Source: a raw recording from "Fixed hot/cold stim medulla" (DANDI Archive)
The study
Two-photon calcium imaging in live larval zebrafish while the water flowing past them is warmed and cooled, to ask how neurons of the medulla represent hot and cold.

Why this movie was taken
It is one of many; optical planes through the hindbrain were recorded one after another, each during its own run of the same roughly 18 min temperature sequence. This is plane index 13 of fish 85 (6 days post fertilisation, nac -/-; Elavl3-H2B:GCaMP6s), aimed at the medulla; neighbouring regions may be in view. One grey panel: each small spot is a neuronal nucleus, brighter when its neuron is active. 171 frames, 0-1068 s, each a 6.3 s average (15 raw frames), so faster events are blurred; 0.893 µm pixels, 1.3 px smoothing, fixed contrast, no motion or bleaching correction. Speckle is photon noise; focus can drift slightly. Approximate temperatures: 24.6 °C at 0 s; 18.4 by 78 s; 25.0 by 102 s; 30.4 by 159 s; 28.6 by 195 s; 33.4 by 215 s; about 32.3 at 252-320 s; cooling to 17.9 by 417 s, held to 497 s; 25.1 at 545-626 s; about 32.3 at 660-732 s; 25.3 by 806 s; about 18 at 920-969 s; about 29 at 1004-1020 s; 25.1 by 1051 s; 30.1 at 1068 s.

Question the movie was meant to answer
Does nuclear fluorescence in this plane change with water temperature, and if so where, when and in which direction?

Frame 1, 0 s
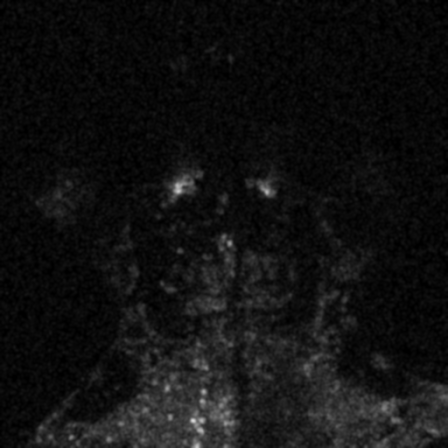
This is the brain of a living six-day zebrafish larva, with its two halves mirrored across a dark midline seam. Histone-tethered GCaMP6s sits in neuronal nuclei and brightens as calcium rises during firing. Because nuclear calcium and the sensor decay over seconds, the signal reports sustained drive rather than single spikes.

In larval zebrafish, trigeminal and other somatosensory neurons are known to detect skin temperature and pass it to the hindbrain. There, neurons that follow absolute temperature, its rate of change, or only warming or cooling help shape swimming. The coming heating and cooling steps will test which of these responses, if any, occur here, and whether repeated steps recruit the same cells.

At 24.6 °C, before the first cooling, the plane is in its starting state. Two paired clusters flanking the midline are brightest, dimmer nuclei form bands in both halves between them and a broad, nucleus-rich region, and several compact bright nuclei lie beside the midline in that region. In other planes of this fish the hindbrain tapers tailward on the paired-cluster side and ends in cerebellum-like tissue on the broad side, so the broad region is probably rostral and the clusters caudal, where the inferior olives would be one guess. The clusters could be tonically active, but high sensor expression would look the same, and one frame cannot separate them. The stronger signal on one side of the seam may likewise reflect a tilted plane.

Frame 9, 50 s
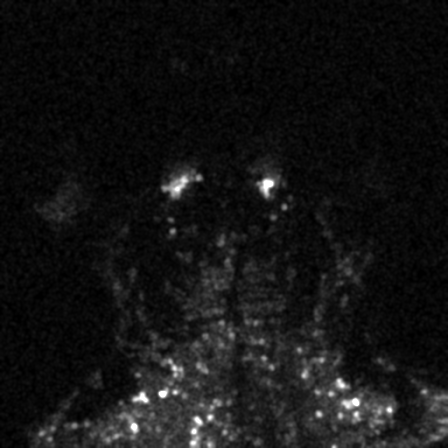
Scattered neurons in the broad, nucleus-rich region gain nuclear calcium as the water cools toward 18.4 °C, making cold or falling temperature a plausible drive. Recruitment is staggered: a few nuclei on one side of the seam brighten strongly by 19 s, when the water has fallen only about half a degree, and lateral groups on both sides are bright by 44-50 s, near 22 °C. The early starters may therefore reflect the onset of laser scanning or very high sensitivity, while the later, bilateral rise fits cooling better. The paired clusters also brighten, which favours changing activity over expression alone, and a few isolated nuclei between them and the bands light up on both sides.

The banded tissue stays dim, so this is not a uniform rise in sensor brightness. However, its texture shifts and a small midline group fades, suggesting focus drift that could bring some nuclei into view and exaggerate the one-sided start. Still, several of the bright nuclei hold their positions once lit, as sustained firing would predict. Arousal or swimming could also contribute; the return to 25 °C and the later coolings will help separate these.

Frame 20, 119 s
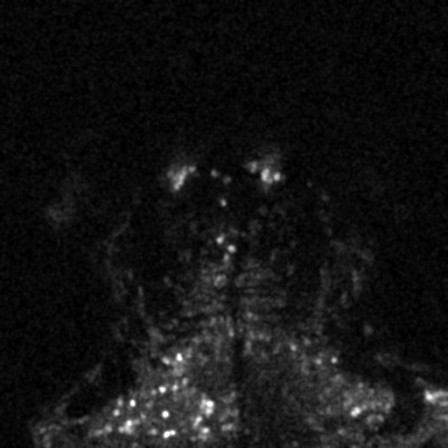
Cold-phase activity builds until the water is near its coldest, then collapses as it rewarms. By 75 s many neurons on both sides of the nucleus-rich region are bright, joined by lateral nuclei and some in the banded tissue. Dimming has begun by 81 s, within the first seconds of rewarming, most are dim by 88-94 s, and by 107 s, near 25 °C, only a few stay bright.

The first dimming comes while the tissue still looks much as it did at 75 s, so focus drift alone cannot explain it; by 94-107 s the plane has clearly moved, and that movement probably adds to the later losses. This timing favours cold or cooling as the drive and weakens laser onset, though one trial cannot exclude swimming or arousal. The rapid fall suggests that rewarming removes the drive, perhaps with active inhibition.

At 119 s a different set is bright: nuclei near the midline, between the paired clusters and the bands, and many on one side of the nucleus-rich region. The water is then slipping slightly, from 25 toward 24 °C, and the next heating has not begun, so warmth does not explain them. Much of the rise in the nucleus-rich region is gone by 126 s, which suggests a spontaneous or swim-related burst, although the plane has visibly shifted and newly exposed nuclei could contribute.

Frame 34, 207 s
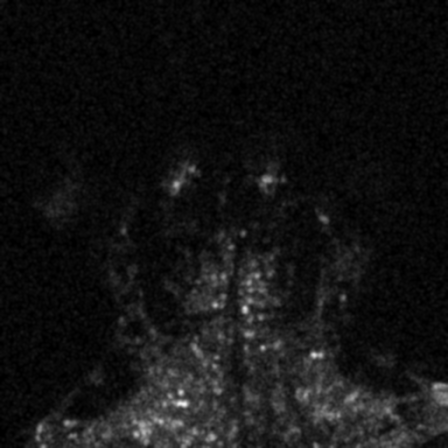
Neurons in the banded tissue on both sides of the midline light up in brief bursts each time a warming carries the water to about 30-32 °C. The first comes at 157 s: the bands brighten on both sides within one average, together with the nucleus-rich region, and are mostly dim again by 163 s although the water stays near 31 °C. A similar burst follows at 207 s, during the second, hotter warming. Rapid warming is a plausible drive, perhaps through swim attempts that heat provokes; neither lasts as a response to steady heat would.

Most of the set lit at 119 s has faded by 151 s while heating proceeds, leaving only a few bright nuclei, which again argues against warmth sensitivity there.

Focus matters. The tissue takes on a different texture near 30 °C (163-176 s), regains much of its earlier look at 195 s as the water slips to 28.6 °C, then shifts again by 207 s, so the plane probably moves with temperature. Yet the banded nuclei are brighter at 207 s than in the similar view at 176 s, and at 157 s than at 163 s, so real activity is plausible on top of the shift. The paired clusters shrink and dim in the hot views, which displacement could explain. The longer hot hold will test whether any activity lasts.

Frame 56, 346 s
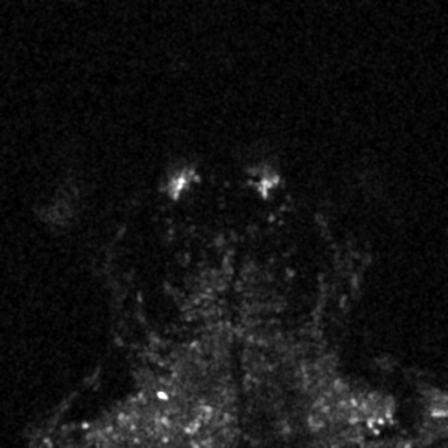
The banded-tissue neurons do not hold their activity through the heat: after a weaker flicker at 220 s, near the hottest moment, most of their bright nuclei have faded by 232 s and stay dim through the hold near 32 °C. That fits a brief response to warming or to the hottest moment, but the tissue texture also changed between 207 and 232 s, so some of those nuclei may simply have left the plane.

From 251 s the view is steadier, making activity easier to read. A small lateral group in the nucleus-rich region, on one side, brightens as the hold begins and stays bright to 346 s, a candidate for sustained heat drive, though it has dimmed only slightly with cooling so far. A few midline nuclei between the bands and the paired clusters peak near 276 s and then fade. One intense nucleus on the opposite side is bright at 276 s, dim at 302 s and bright again by 320 s, so constant heat alone does not explain it.

As cooling begins, both paired clusters brighten by roughly half by 346 s, as in the first cooling, which strengthens the case for real activity. Broad cold-phase recruitment has not yet reappeared.

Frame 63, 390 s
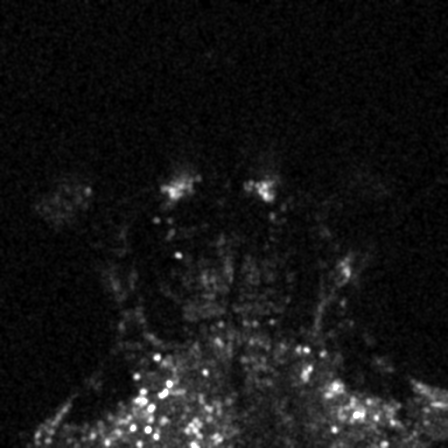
Cooling again recruits neurons across the nucleus-rich region, repeating the first cold-phase response from a hot start. Up to 358 s activity stays sparse; by 364 s a few more nuclei are bright on one side, and by 377 s, near 24 °C, many are lit there, with about half as many on the other. Starting this far above the cold extreme suggests that some neurons respond to falling temperature as well as absolute cold; the cold hold will separate these.

The plane shifts again between 358 and 377 s, so some nuclei may have simply come into view. From 377 to 390 s, however, the texture is steady while an isolated nucleus beside the banded tissue and a lateral group on the opposite side keep brightening, as rising calcium would predict.

The candidate heat group fades gradually as the water cools, falling by nearly half between 320 and 377 s and further by 390 s, consistent with heat drive but confounded by the shift. The paired clusters reshape without brightening further after 358 s, weakening my reading of them as simply cooling-driven.

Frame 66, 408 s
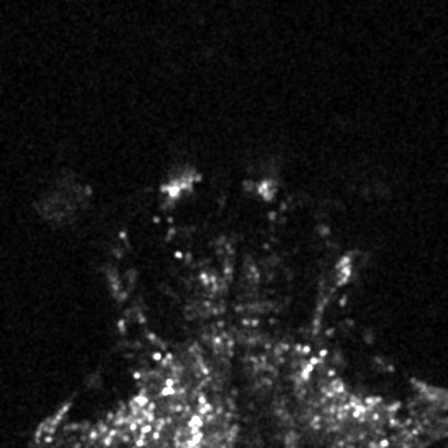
Cold-phase recruitment spreads from the nucleus-rich region into the bands and across the midline as the water approaches 18 °C. A small group in the banded tissue switches on by 396 s on one side and keeps its place through 408 s, while fainter nuclei appear across the midline only by 408 s. The nucleus-rich region gains active neurons on both sides, including some near the midline, and lateral groups strengthen on both flanks. This order suggests different cold thresholds or slower integration in later cells, although temperature and its rate of change are still changing together.

The isolated nucleus beside the bands stays bright, as does a pair between the bands and the nucleus-rich region, so the plane has not moved grossly. Some drift probably continues, because one lateral cluster in the nucleus-rich region dims while close neighbours brighten. The paired clusters do not rise together: one brightens strongly while the other barely changes, so cooling may drive one side or drift may hide the other. The coming hold near 18 °C will separate sustained cold drive from responses to falling temperature.

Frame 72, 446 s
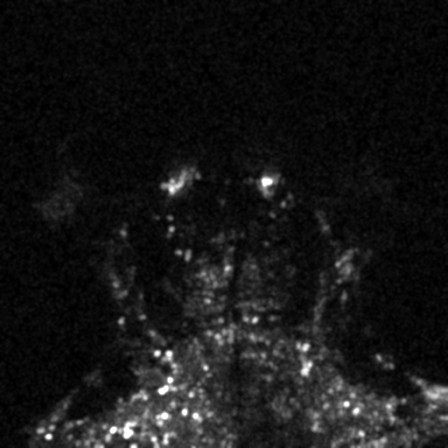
Much of the cold-phase activity fades once the water stops cooling, so many of these neurons probably respond to falling temperature or adapt to steady cold. The nucleus-rich region stays strongly active on both sides through about 421 s, then loses bright nuclei gradually until 446 s, although the water is held near 18 °C. The one-sided group in the banded tissue and the isolated nucleus beside it also dim, mostly after 427 s. This decline over tens of seconds could reflect falling drive, blurred by slow clearance of nuclear calcium and sensor decay.

Other neurons remain bright, including small lateral groups on both sides at the edge of the nucleus-rich region nearest the bands, making them candidates for sustained cold drive. The pair between the bands and that region also persists, which argues against gross bleaching or loss of the plane. Still, one paired cluster becomes more compact and the isolated nucleus's neighbour brightens as it fades, so slow drift probably contributes to some losses.

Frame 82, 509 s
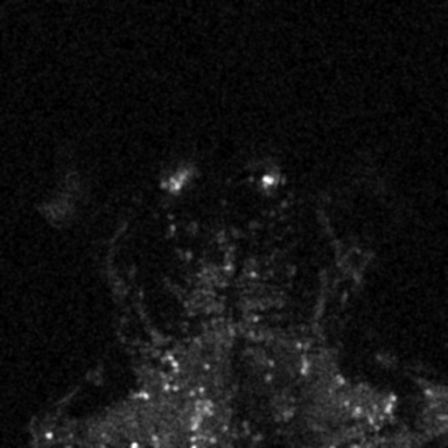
Neurons throughout the plane reactivate together at 452 s in unchanged cold, and only then does the remaining cold-phase activity run down. Within one average the nucleus-rich region, the bands on both sides and nuclei near the midline all brighten, and most of that gain in the nucleus-rich region is gone by 459 s. No temperature step accompanies it, so a swim attempt or arousal is a plausible trigger. The nucleus-rich region then loses bright nuclei on both sides from 465 to 490 s, although the water stays near 18 °C, which strengthens the case for adaptation or responses to falling temperature. The midline row at its band-side edge and one of the pair beside the bands also fade by 477 s.

The lateral groups at that edge remain bright on both sides through 496 s, then dim by 509 s, soon after warming starts. They are the best candidates here for sustained cold drive. Two nuclei beside the midline in the banded tissue follow different courses: one switches on abruptly at 452 s, with the shared event, and weakens slowly from 490 s, while the other is strong at 471-484 s and fades by 509 s. The first outlasts the event by about 50 s, so cold may sustain firing that an internal event starts.

Drift probably adds to the losses, because tissue resolved as separate nuclei at 446 s has become diffuse by 509 s. The paired clusters persist, so the loss is not a uniform dimming.

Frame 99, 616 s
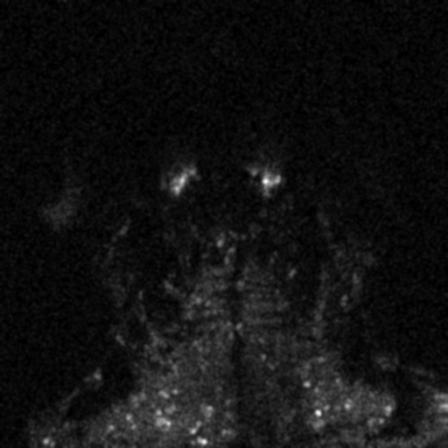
The return to a steady 25 °C leaves the nucleus-rich region much quieter, as expected if cold or cooling was driving it. Scattered neurons there are still bright at 528 s during rewarming, but most have dimmed by 547 s, and few stand out at 565-578 s. Not all share that decline: a pair beside the midline is brightest at 528 s and fades by 565 s, while a compact group farther from the bands stays bright to 565 s. These may respond to warming, or clear calcium slowly.

Activity then returns without a temperature step. By 597 s, nuclei brighten on both sides, and by 616 s a partly different set is bright. One lateral group at 597 s closely matches the position of a cold-hold candidate seen at 509 s, which weakens my reading of that group as driven only by sustained cold. Spontaneous or swim-related firing is plausible, though slow drift could also return nuclei to view. The banded tissue stays mostly dim, and the paired clusters persist, reshaping slightly.

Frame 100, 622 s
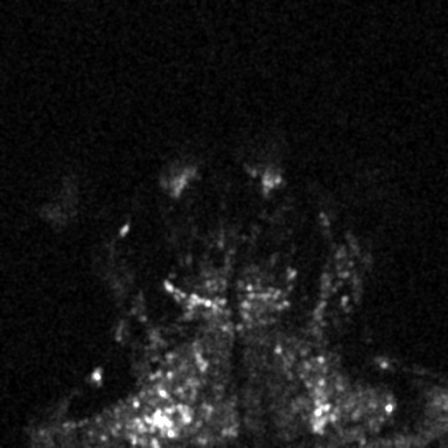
Neurons on both sides of the banded tissue and across the nucleus-rich region switch on together within one 6.3 s average, while the water is still near 25 °C. A row along the bands lights up strongly on one side of the midline and more weakly on the other. Dense groups brighten in the nucleus-rich region farther from the bands, along with isolated nuclei on the flank.

Such abrupt, widespread recruitment without a temperature step points to a shared internal drive, probably a swim attempt or arousal. An early start to the next warming is less likely but possible, because the temperatures are approximate.

The bright nucleus at the outer end of the row was already faintly visible in place at 616 s, and the paired clusters keep their shape while dimming slightly, so a focus jump alone is a poor explanation. Still, a few midline nuclei fade or are replaced, so movement probably contributes. The event shows that band neurons can activate without heat. It lights a largely different set of them from the bursts at 157 and 207 s, however, so those may still depend on warming, although the plane has also shifted since then.

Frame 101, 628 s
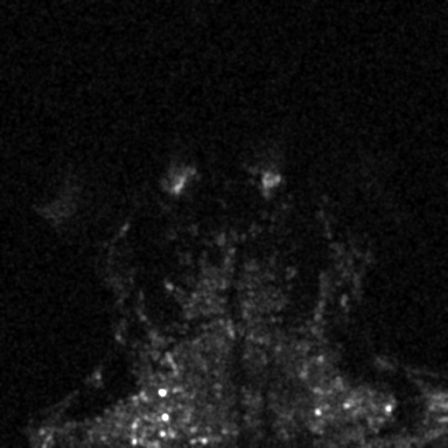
The shared activation ends almost as abruptly as it began: by 628 s, just as warming is due to start, the row of banded-tissue neurons has fallen to near background on both sides. Its outermost nucleus stays dimly visible in place, several flank nuclei fade, and the dense groups in the nucleus-rich region thin to a few bright nuclei. A brief swim-related or arousal burst remains plausible.

Nuclear GCaMP6s usually clears over several seconds or longer, however, so such a complete loss between successive averages is faster than I would expect from calcium decay alone. A brief displacement of the brain probably contributed, and I dismissed a focus jump too readily at 622 s. That also makes the event weaker evidence that the bands activate without heat.

Isolated nuclei on both sides of the nucleus-rich region stay bright in place, and the paired clusters persist, so the plane was not lost altogether. No clear warming response is visible yet.

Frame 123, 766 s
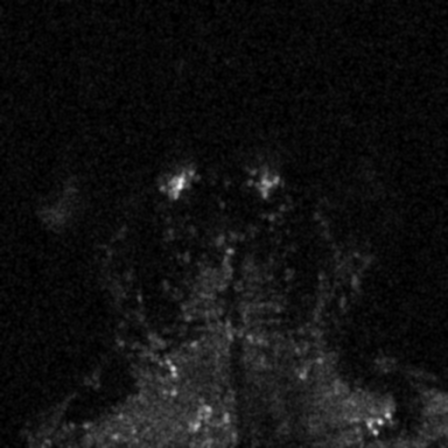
The second large warming again recruits neurons beside the midline in the banded tissue as the water passes about 30 °C. Several are bright, mainly on one side, at 647-660 s and most have faded by 672 s, although the water stays hot. This repeats the short-lived responses at 157 and 207 s and strengthens warming as a drive there, though the plane shifts during every warming. A faint, single-average brightening of the bands at 722 s, in steady heat, shows that warming is not always needed.

Other neurons become active during the heat hold. A midline nucleus between the bands and the paired clusters brightens by 672 s and keeps its place to 766 s, weakening only slightly as the water cools. Midline nuclei near there also brightened in the first hold, so it is a candidate for sustained heat drive. Lateral groups in the nucleus-rich region emerge between 697 and 741 s; one occupies the place of the first hold's candidate heat group and, as then, rises only after tens of seconds of heat, which favours slow integration of heat or a plane that returns to the same depth.

The paired clusters fall by up to half as the water warms to about 30 °C, recover partly by 697 s and brighten further once cooling begins, so they vary inversely with temperature here. Broad cold-phase recruitment is still absent.

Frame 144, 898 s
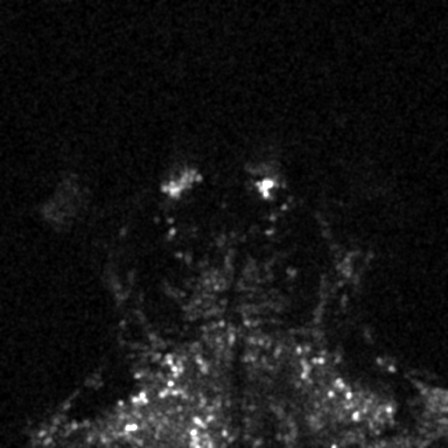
Neurons across the nucleus-rich region fire strongly as the water is driven toward 18 °C: a lateral group and one near the midline are brighter by 880 s, then dense sets light up on both sides by 898 s, including a row at the edge nearest the bands. The banded tissue keeps nearly the same texture and position, so this third recruitment is harder to blame on drift. Isolated nuclei between the paired clusters and the bands also brighten, and one cluster intensifies, as in the first cooling; the other had already brightened by 797 s during the fall from 32 °C.

That fall, to 25 °C, recruited few cells in the nucleus-rich region, so falling temperature alone is probably not enough; many neurons there seem to need cooling into the colder range, though cooling rate could matter. This narrows my 390 s reading.

The midline nucleus between the bands and the clusters fades by 792-810 s, and the lateral heat-hold group fades over the same cooling, supporting heat drive. The lateral groups at the band-side edge stay active on both sides through 854 s, mostly near 25 °C, so neither heat nor cooling alone explains them.

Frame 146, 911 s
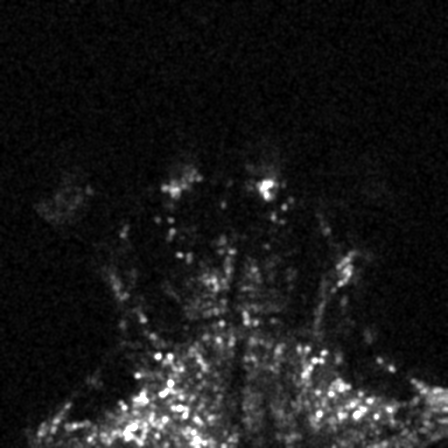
Neurons on both sides of the nucleus-rich region keep joining the cold response as the water nears 18 °C. Many more nuclei are bright by 911 s, and lateral groups at the edge nearest the bands stay lit in place. The banded tissue follows later, as in the second cooling: beside the midline, one small group strengthens steadily through 905 and 911 s, while another, across the midline where the bands meet the nucleus-rich region, is clear by 905 s and holds. Repetition of this order favours higher cold thresholds or slower integration in these cells, though absolute temperature and cooling remain entangled.

A strip of cells on one flank also brightens, but resolves into separate nuclei as it does so, and tissue on the opposite flank sharpens too. Focus drift therefore probably contributes. An isolated nucleus beside the bands is nearly lost by 905 s, and one paired cluster dims while its partner stays bright, again arguing against a shared cooling drive there.

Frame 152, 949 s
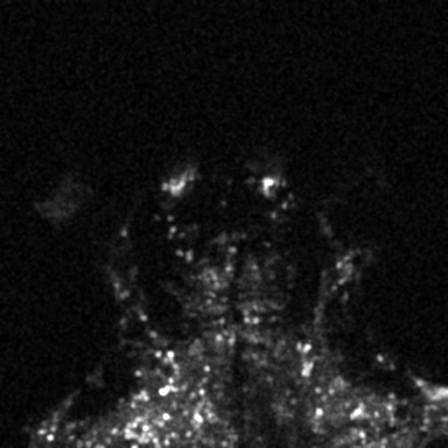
The third cold response peaks as the water reaches about 18 °C and then runs down during the hold, as the second did. Neurons across the nucleus-rich region are brightest around 917-924 s, then thin out gradually on both sides to 949 s with no rewarming. The small banded-tissue group on one side follows the same course, fading mostly after 930 s. This repeat supports responses to falling temperature or adaptation to steady cold over tens of seconds.

Two neurons between the bands and the nucleus-rich region, just across the midline, stay bright throughout, as their counterparts did early in the second hold. The lateral groups at the band-side edge lose some members by 930-936 s while their cores persist, dimming slightly on one side. Both remain candidates for sustained cold drive.

Some losses are probably drift: an oblique strip of nuclei turns into a diffuse patch between 924 and 930 s. The isolated nucleus beside the bands fades while its neighbour holds or gains, as at 446 s, so either the cells or the plane's displacement repeats with temperature. One paired cluster brightens as the other weakens.

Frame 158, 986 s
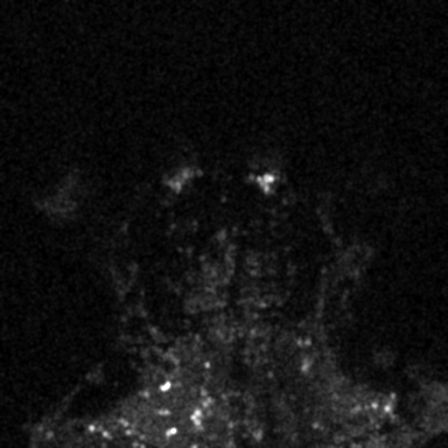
Rewarming shuts down most of the remaining cold-phase activity, as it did after the first cooling. Neurons across the nucleus-rich region begin to dim by 974 s and most are near background by 986 s, apart from a scattered set on one side. The lateral groups at the band-side edge follow: one is almost lost and the other is faint, which supports sustained cold drive there. Fading starts while the tissue keeps its texture, so loss of drive is likely, although the diffuse look at 986 s suggests a late focus shift adds to it.

Before rewarming, activity rebounded in unchanged cold at 955-967 s. The nucleus-rich region recovered only part of its peak, but the banded tissue on both sides became at least as bright as when the water first reached 18 °C, and midline nuclei joined. The earlier rundown was therefore not simple adaptation, as I suggested at 949 s; a swim or arousal event like the one at 452 s could have reactivated these cells. A banded-tissue nucleus beside the midline switches on abruptly with this rebound, holds to 980 s and is lost by 986 s. A nucleus in nearly the same place did this at 452 s, so an internal event may start firing that cold then sustains, rather than slow cold integration. One compact bright spot in the nucleus-rich region persists, so its drive is not cold alone or its calcium clears slowly.

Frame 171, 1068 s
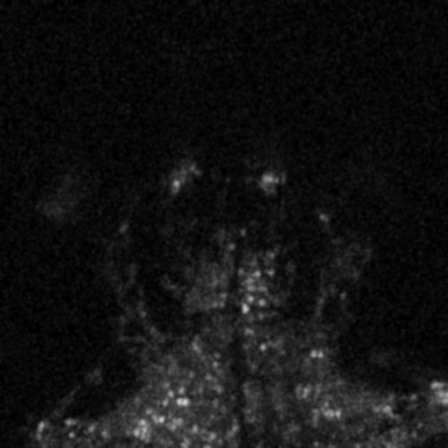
Neurons in the banded tissue burst twice as the water is warmed to about 29-30 °C, repeating the earlier heat-linked events. At 1005 s, as the rise from 18 °C reaches about 29 °C, bands on both sides and much of the nucleus-rich region light up within one average, and they are quiet again by 1011 s although the water stays near 29 °C. At 1068 s, as the last warming reaches about 30 °C, the bands switch on again, mainly on one side, with nuclei across both sides of the nucleus-rich region.

The tissue looked broadly similar at 999 and 1011 s, on either side of the first burst, so real activity is more likely than a focus shift alone, although the plane moves during each warming. Each large or rapid warming to about 29-32 °C has now lit the bands (157, 207, 647-660, 1005 and 1068 s), always briefly where the end can be seen. That favours the passage through this range during warming over steady heat as the trigger; heat-provoked swimming could be the immediate cause. The recording ends before the last burst's duration can be judged.

My 986 s note overstated the shutdown: neurons far from the bands on one side are strongly active at 993-999 s during warming, and broad quiet arrives by 1011 s. Across the run, cooling into the cold range gives the largest and most sustained recruitment, while responses to warming are brief but recur.

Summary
Skin thermosensors are known to pass temperature to the hindbrain; here, nuclear GCaMP6s reports sustained firing in one plane of this larval brain. Its largest response is recruitment by cold. Neurons across the nucleus-rich region, probably the rostral part of the field, became active on both sides as water approached 18 °C (44-75, 377-421 and 880-924 s). A small banded-tissue group joined late in the second and third coolings. Much activity ran down during both long cold holds, interrupted by rebounds at 452 and 955-967 s, so many cells probably adapt or follow falling temperature; lateral groups nearest the bands lasted longer. Rewarming was followed by quiet, sometimes delayed.

Warming recruited banded-tissue neurons in brief bursts at about 29-32 °C (157, 207, 647-660, 1005 and 1068 s). A lateral group brightened slowly in both hot holds and faded on cooling, and a midline nucleus did so in the second. Bursts also arose without a temperature step (622 s near 25 °C, 452 s in cold, faintly at 722 s in heat), probably from swimming or arousal. The paired clusters tended to brighten with cooling and dim with warming, though not always together. The plane shifted with temperature throughout.

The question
Yes, with limits on which cells. Nuclear fluorescence rises with cooling toward 18 °C in the nucleus-rich region on both sides, and falls during cold holds or after rewarming. The sparse 346 s frame against the densely active 898 s frame shows this best, because the banded tissue looks similar in both. Banded-tissue neurons brighten briefly as warming reaches about 30 °C, best seen at 157 and 1005 s, each quiet one average later; similar whole-field rises accompany most of these warmings in three other planes of this fish. Bands also lit up near 25 °C at 622 s, in a different pattern. The paired clusters vary inversely with temperature, here and in the neighbouring plane, so they are candidates for suppression by warmth, but even dim tissue well away from them brightens somewhat in the cold, so optics or focus contributes. Temperature-linked focus shifts and unmonitored swimming limit cell-by-cell conclusions, and without anatomical registration I cannot say which responding cells belong to the medulla.

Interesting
1. Sparse nuclei between the paired clusters and the bands lit on both sides during the first and third coolings (44-50 and 898 s). They could be a small bilateral cold-responsive population. Confidence is low to moderate, because drift could expose them. Volumetric imaging with a calcium-independent nuclear marker and atlas registration would test this.

2. Banded-tissue neurons burst in a similar pattern at 157, 207, 1005 and 1068 s, all during warming, but in a different pattern at 622 s, near 25 °C. They may carry motor signals, with warming favouring one kind of swim and spontaneous arousal another. Confidence is low to moderate, as the plane also sits at a different depth in warm water and movement could mimic the 622 s event. Faster imaging with tail recordings, with and without paralysis, would separate these.

3. Cooling from 32 to 25 °C recruited few nucleus-rich cells (to 806 s), whereas cooling below 25 °C recruited many. This suggests a cold threshold gating a response that then adapts. Confidence is moderate, though recruitment near 24 °C at 377 s and unequal cooling rates complicate it. Matched-rate ramps from different baselines, with long holds, would test it.

